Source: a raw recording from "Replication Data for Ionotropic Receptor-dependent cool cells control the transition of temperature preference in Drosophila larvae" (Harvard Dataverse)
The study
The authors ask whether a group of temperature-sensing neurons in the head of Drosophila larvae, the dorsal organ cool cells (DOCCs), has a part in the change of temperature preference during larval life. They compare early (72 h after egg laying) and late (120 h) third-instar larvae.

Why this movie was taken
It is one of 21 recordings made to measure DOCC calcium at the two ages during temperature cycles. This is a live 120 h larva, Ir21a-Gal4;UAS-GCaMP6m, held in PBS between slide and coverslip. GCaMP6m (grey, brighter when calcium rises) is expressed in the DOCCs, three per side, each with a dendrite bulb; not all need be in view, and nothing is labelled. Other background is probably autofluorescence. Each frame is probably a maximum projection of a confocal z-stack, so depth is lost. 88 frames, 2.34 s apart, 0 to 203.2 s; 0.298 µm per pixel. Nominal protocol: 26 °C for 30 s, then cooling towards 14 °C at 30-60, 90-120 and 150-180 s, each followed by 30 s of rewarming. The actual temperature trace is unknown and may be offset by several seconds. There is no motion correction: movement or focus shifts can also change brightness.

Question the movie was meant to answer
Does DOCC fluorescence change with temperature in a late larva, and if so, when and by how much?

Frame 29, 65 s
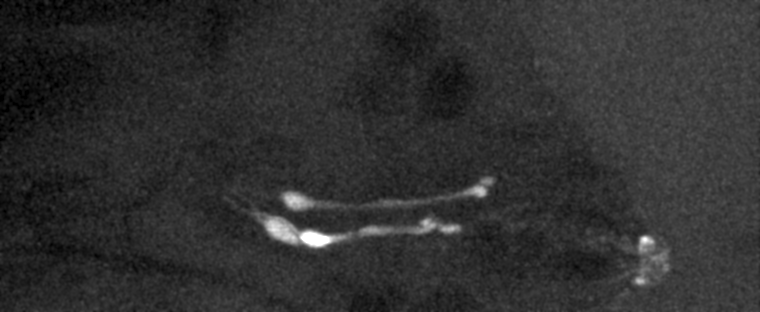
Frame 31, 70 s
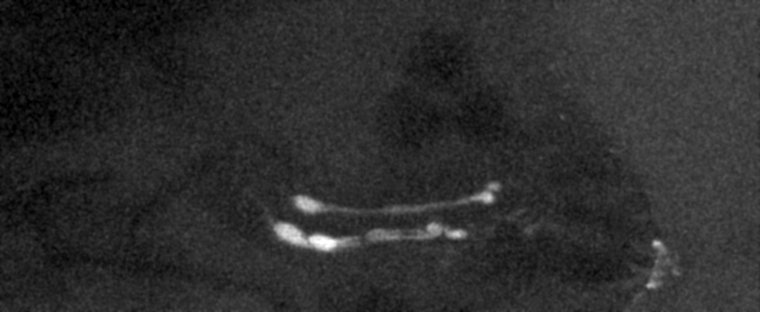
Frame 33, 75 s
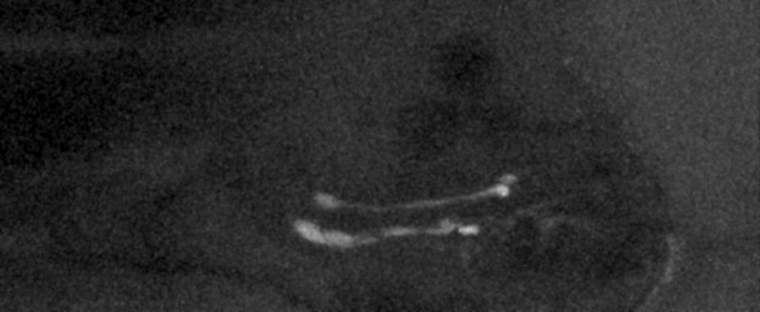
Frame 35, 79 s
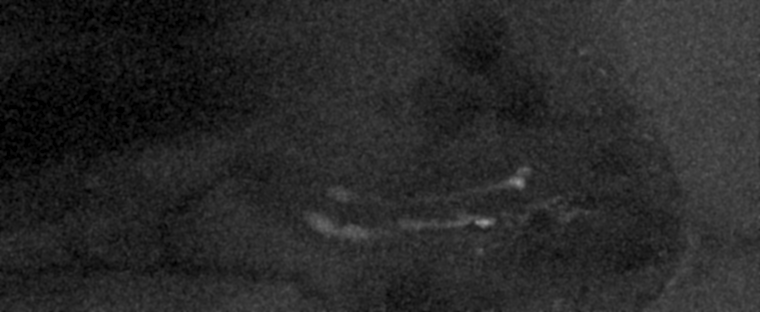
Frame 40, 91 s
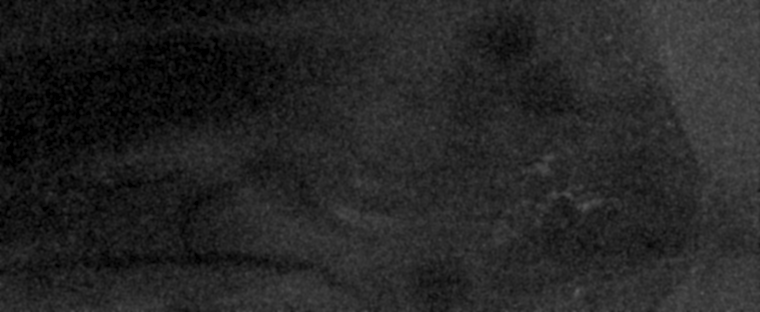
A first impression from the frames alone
Third cell shows a second, late step that recurs close to each nominal end of cooling (about 61-65, 121 and 185 s). The third cell does not only start late. It sits at an intermediate level (105-114 s, 173-180 s), then steps to the display ceiling at 121 s and again between 180 and 185 s. In cycle 1 it is already bright at 49-54 s but becomes most saturated at 63-65 s. The lower bulbs appear or sharpen at the same times. The spacing is near 60 s and the step precedes the shared fall by only about 5-7 s, so it may mark the coldest point (an absolute cold threshold) or the turn to warming, not a slow rise. The third step is the strongest case: the somata barely move and the head tip does not change. Established: the B-type cool cell responds more slowly and at lower temperature [PMC11459462]. Inference: a threshold or regenerative calcium step, or a brief response at the turn. A depth reversal at the temperature turn could mimic it.

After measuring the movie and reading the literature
Late jump in one cool-sensing cell, perhaps focus
In one fly larva, one of three cold-sensing nerve cells jumps in brightness near the end of cooling (clearly in two of three coolings), and because the imaged depth seems to shift at that moment in sister recordings, the jump cannot be taken as a real nerve response, although the cleanest jump shows no clear sign of a depth shift.

What would decide this is missing: the z-slices, a calcium-independent marker and the temperature trace. What follows concerns one cell in one larva.

Two cool cells brighten together soon after cooling starts. The third, lying further forward, follows later. That fits the published slower, anterior B-type cell (PMC11459462); its identity is inferred.

The question was whether the third cell jumps again close to each end of cooling. Its soma does so in two of three cycles, only one of them unclipped. In cycle 3 it goes from about 75-80 to 212 between 177.5 and 184.5 s, while the other somata stay near 132 and 147. In cycle 2 the jump at 121.5 s reaches the display ceiling. In cycle 1 the soma jumps at 49 s, as the head moves, and stays clipped. The lower bulb rises late in three of three cycles. The plateau before the step differs (about 190 and 75), which does not suit a fixed second threshold.

The leading explanation is a depth change, at about 55%. Each frame is probably a maximum projection of a limited stack, so a cell entering the stack would look like a cell switching on. In sister larva 1511 a late bulb appears in three of three cycles with a faint structure that is dim in cooling and bright in warmth, so unlikely to report cool-cell calcium. In 1553, by eye in two of three cycles, a bulb sharpens while the other soma and axons fade and a head-tip crescent comes into view. In the main movie the head tip nearly doubles in the step frame of cycle 2.

Several measurements go the other way. In cycle 3, the cleanest step, the tip, the other somata and the upper bulbs are flat, and the background outside the neurons shows no clear step. The axons fade around all three steps, but not always in the step frame: in cycle 1 they rise first, and in cycle 3 they briefly recover. Axon loss could also be real calcium decline. In 1511 the bulb starts to rise before the other structure appears. In 1544 the axons drop near the turn without a consistent switch in two background structures. A real late rise therefore remains possible, at about one in three.

The source paper pools cells and, in the text and captions read, does not describe the step. The authors used Definite Focus.2, which need not follow tissue movement inside the larva (inference). No paper read in passages reports it, but Klein et al. 2015 could not be opened. Left as new, if real, is only the second step. As it stands, this recording cannot separate a threshold from a focus shift.

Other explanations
A. A real calcium rise of the third cell late in cooling, about 35%, most of it (25%) a true two-stage response. For: cycle 3 is unclipped, the cell doubles in two frames and its bulb rises, while neighbours and tip are flat. The cell is the most anterior and late, as described for B-type cells. Against: 1 larva and 1 unclipped cycle; the intermediate level differs 2.5-fold between cycles; the cycle 1 soma jump came 11 s before the nominal end of cooling; depth cues occur at the same phase in 2 other larvae. Reported B-type activation near 26 C does not predict a second threshold near 14 C.
B. A brief response to the turn itself, about 4%. For: times near 60, 120 and 180 s. Against: all cells fall soon afterwards, as expected on warming; temperature not known.
C. Clipping or overlap with the rear soma and dendrites in the projection, about 5%. For: cycles 1 and 2 reach 255 and the two somata touch. Against: cycle 3 is unclipped, the rear soma is flat and the bulb rises too.
D. Bleaching, splice or display change, below 1%: other somata and the median background are continuous.

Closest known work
Nearest: PMC11459462 (opened by passages), DOCC imaging on the same model of microscope. Two A-type and one B-type DOCC per ganglion; B-type is the most anterior, tends to have shorter dendrites and is slower; it cites Klein et al. 2015 for activation at about 32 C (A) and 26 C (B). Same: an anterior, later cell. Left as new, if real: only the second step near the end of cooling, not mentioned in the passages read. PMC8055001 (opened by passages, source paper): pooled DOCC responses only. PMC9701816 (opened by passages): IR92a affects DOCC deactivation; no second step in those passages. Klein 2015, PMC4299240: tried, not available, so its traces are unchecked. PMC7318612 (search abstract only): z-motion artefacts in two-photon... imaging of behaving mice, a related artefact in a different system.

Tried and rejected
Background PCA outside the neurons as a depth gauge: a first run looked like a clean switch at frames 52-53 and 78-79; a wider mask made it weaker, partly tip-dominated, and the step statistic was not raised in cycle 3. Dark-blob and speck brightness as depth gauges: the blob showed no usable change; the speck fell 26.4 to 15.8 at frame 53 but did not change in cycle 3 (28.5, 27.0, 22.2, 23.4 at frames 77-80). Whole-movie correlation of late bulb with wavy structure in 1511: rho 0.15, not significant. 1544 somata saturate and cannot be a negative control. Automatic tracking in 1553 jumped between structures, so 1553 was judged by eye. Not run, call limit: the weak texture right of the lower bulbs as a depth gauge in cycle 3.

